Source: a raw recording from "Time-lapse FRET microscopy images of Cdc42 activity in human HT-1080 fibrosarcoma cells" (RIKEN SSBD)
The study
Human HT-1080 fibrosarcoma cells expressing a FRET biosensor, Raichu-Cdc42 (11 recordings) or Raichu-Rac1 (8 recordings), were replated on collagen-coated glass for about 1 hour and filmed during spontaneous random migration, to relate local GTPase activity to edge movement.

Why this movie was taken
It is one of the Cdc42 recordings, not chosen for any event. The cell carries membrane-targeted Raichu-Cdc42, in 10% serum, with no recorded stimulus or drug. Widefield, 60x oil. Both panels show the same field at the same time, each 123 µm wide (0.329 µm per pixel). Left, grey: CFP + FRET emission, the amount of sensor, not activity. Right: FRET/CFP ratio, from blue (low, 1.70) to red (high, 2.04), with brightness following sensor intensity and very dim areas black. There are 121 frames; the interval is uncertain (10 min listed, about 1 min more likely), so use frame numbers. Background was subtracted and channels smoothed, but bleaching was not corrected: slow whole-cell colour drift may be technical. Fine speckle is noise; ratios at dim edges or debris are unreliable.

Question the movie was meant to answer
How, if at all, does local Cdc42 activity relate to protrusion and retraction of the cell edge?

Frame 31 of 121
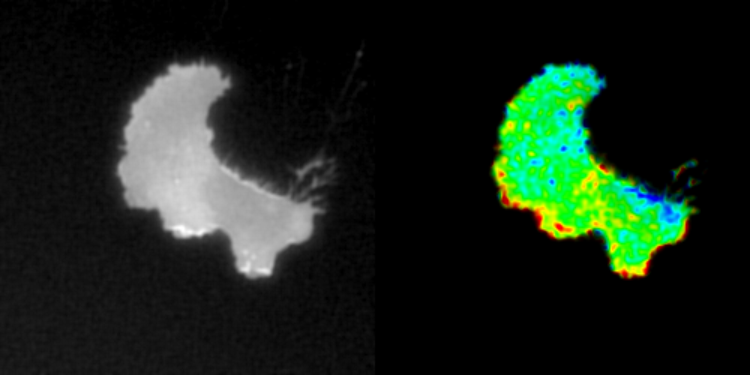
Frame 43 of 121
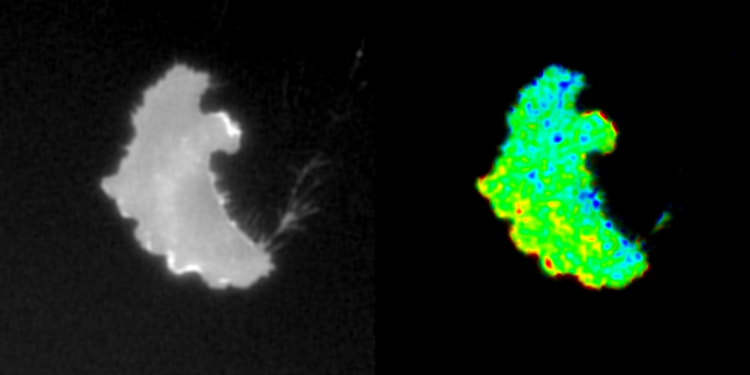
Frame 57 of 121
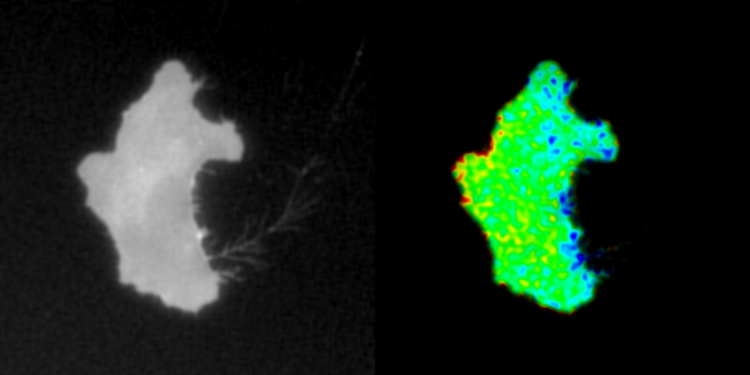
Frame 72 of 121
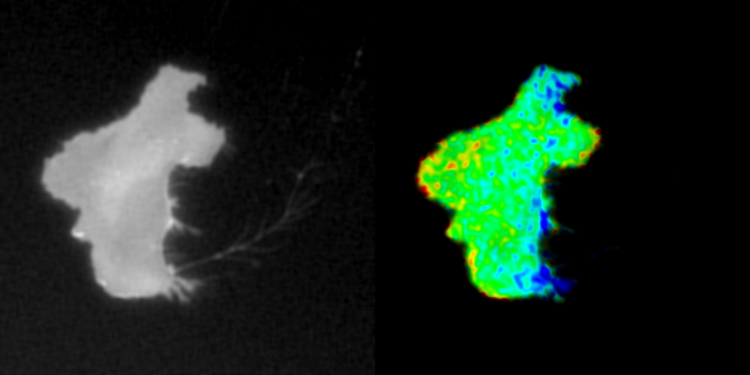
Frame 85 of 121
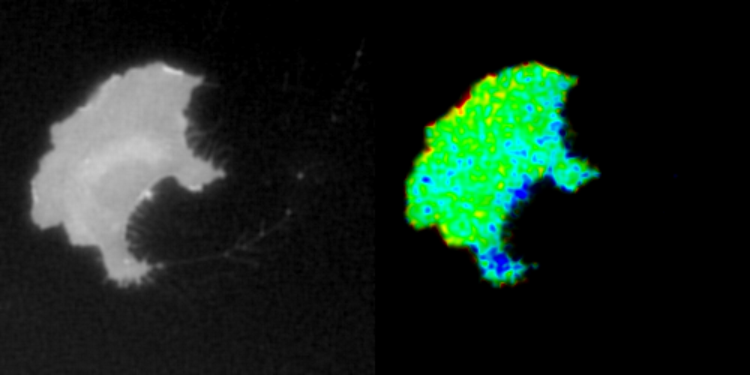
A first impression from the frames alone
The Cdc42-active sector may travel along the cell edge in one direction, rather than jumping between fronts. Seen: the strongest interior activity lies behind the lower margin (31-38), then the lower-outer corner (45), outer bump (57), upper part of the outer side (66-69), notch (79-85), arm shoulder (90) and arm top (97-100). This is one ordered passage around the outer margin, and the advancing edge follows the same order. A shorter earlier passage in the same sense may occur in frames 7-21 (lower-outer rim, outer front, upper arm). A third after frame 103 is weaker, because the late lobe and outer side were active together. Established: excitable actin/GTPase systems can support laterally travelling protrusion waves. Inference: the repeated front changes, read in the notes as separate fronts competing, could instead be a slow lateral wave that restarts at the lower end after fading at the upper end. A consistent sense would suggest a handed or geometry-guided system, but one cell gives at most three passages, and I picked out the order by eye.

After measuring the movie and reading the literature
Active Cdc42 front turns with the cell
In one crawling cancer cell the zone of high Cdc42 activity swings steadily round by about 95 degrees in the middle of the movie, but the cell's trailing edge swings round by about as much, so a slow turn of the whole cell explains it better than a wave of activity running along the edge.

A crawling cell has a front, where Cdc42 is active and the edge advances, and a rear that retracts. The first reader saw the active zone of this HT-1080 cell pass in order from the lower margin up the outer side to the upper arm, and suggested a wave running along the edge in one direction.

First, what failed or could not be tested. Which end drives the turn cannot be told: no lag was found. Over the whole movie, alignment with the cell's shape is no better than a time-shift null allows. No Rac1 recording was available.

The order itself is real, once, in this one cell. From frame 37 to 91 the active sector swings from 141 to 238 degrees, and four depths below the edge agree. Protrusion goes with it, about two frames earlier.

But that order was judged against the image frame. The concave rear turns too, at 1.66 against 1.64 degrees per frame. Seen from the rear notch, the active zone stays opposite, at 86-118 of 200 perimeter units, from frame 31 to 100. A synthetic wave of 1.9 degrees per frame on the same outlines was recovered as 1.45-1.81 on all four axes tried; the real values were -0.51 to +0.82. Much of the positive drift on the shape axes is also given by a sector that is truly fixed, though the minor axis keeps an excess over frames 37-97. A modest flank bias is therefore not excluded.

Outside this stretch the sector does move relative to the rear, by 85-94 degrees before frame 43 and after 97, but not as one repeating wave. In frames 7-16 two patches on either side of a cleft converge; averaging makes this look like rotation. The sector then swings backwards, and after frame 103 two patches coexist.

Across four cells there are 18 ordered turns, 9 in each sense, and no significant asymmetry in any cell. So no handedness is seen. Nor is turning with the body a general rule: shape follows activity in 4 of 18 turns, migration direction in 11 of 18. In cells that wander, activity goes round a shape that does not turn with it, in line with the wave-like lateral protrusion that the matched paper, PMC4669460, reports for randomly moving cells.

The best reading (inference, about 70%, for frames 37-97 of this cell) is a slow turn of a polarized cell with Cdc42 at its front. Its mechanism is untested. That paper already contrasts lateral spread with a restricted front, and Cdc42 asymmetry predicting turning is already stated for neutrophils. The finding is ordinary; its use is the reminder to measure edge waves relative to the cell's own rear.

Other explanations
1) One-way excitable wave round the margin that restarts at the lower end (the first reader's reading), about 8%. For: near-monotone lab order, Spearman 0.96; direction-symmetric surrogates reached that in any sampled 73-frame window in 0.25% of trials, though a net turn of 67 deg arose in 8.5%. Against: no drift from the notch; the first passage is two converging patches; the reset runs backwards; two patches coexist late; 9 versus 9 senses overall.
2) Turn with slow lateral bias, fresh activity favoured on the clockwise flank so that the front steers the body: about 25% as a partial contribution (overlaps the best explanation). For: minor axis +0.82 and hull +0.51 over frames 37-97, above the +0.35 and +0.25 expected from a fixed sector. Against: notch +0.32 versus +0.29 expected, velocity -0.51 versus -0.04; no lead of activity over rear.
3) Competing discrete fronts: about 15% for frames 37-97, and the better description of frames 1-16 and after 103, where separate patches are seen. Against in 37-97: usually one dominant maximum.
4) Handed system, under 3%: 9 clockwise, 9 anticlockwise; image mirroring cannot be checked.
5) Artefact. Could averaging or excerpting have made it? Partly. A first harmonic turns two converging patches into a smooth rotation, as in frames 1-22, and stills judged against the image frame hide the cell's own turn. Widefield projection and ratio at thin edges could add a front-rear gradient that turns with shape, but four depth bands agree, the per-frame median is removed and lab-position R2 is 0.07. As the sole cause of the 37-91 swing, under 5%.

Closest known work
NEAREST: PMC4669460 (opened): same cell line and sensors, probably these recordings. Same: lateral spread of protrusion in random cells, restricted front in persistent cells, protrusion preceding Cdc42 activation. Differs: symmetric spread, no turn of the active sector, no handedness. Left as new: only the description of one cell's turn in a rear-anchored frame, not a new process.
PMC2573959 (opened by keyword): Raichu Rac1/Cdc42/RhoA in randomly migrating HT1080 cells at 1-min intervals; warns that polar-coordinate kymographs cannot quantify lateral movement; no turning analysis found in the passages read.
PMC3305346 (opened by keyword): Dictyostelium protrusive activity travels along the boundary; true along-edge movement, other organism, no GTPase readout.
PMC8595684 (opened by keyword): cites earlier neutrophil work that asymmetry in Cdc42 activity predicts cell turning; same idea, chemotactic leukocytes.
PMC7929972 (opened by keyword): models of GTPase travelling and spiral waves; theory only.
PMC7380942 (abstract only): RhoA/Rac1 waves between leading and trailing edges; different axis and proteins.

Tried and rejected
Space-time spectral asymmetry: no significant direction in 0 of 4 cells had p<0.05. Lag-shift self-correlation of perimeter activity: 2-4 of 200 units over 4-20 frames in the main movie, unstable in cells 01 and 04, so not used there. Rate cross-correlation to find which end leads: flat. Largest-defect centroid as rear axis: jumps between defects, replaced by a tracked notch checked on images. Whole-movie alignment with shape axes: not above a time-shift null. Window-wise Spearman: 73-frame ordered runs also occur in cell10 (0.99) and cell04 (-0.97), not in cell01, so such order is not special. Turning with the body as a general rule: rejected, the hull axis follows in 4 of 18 passages; whole-movie activity-hull alignment is weak in cells 10, 01 and 04 (0.38, 0.24, 0.50, the last at a 161 deg offset). Notch tracking was done for the main cell only. A Rac1 movie could not be opened.

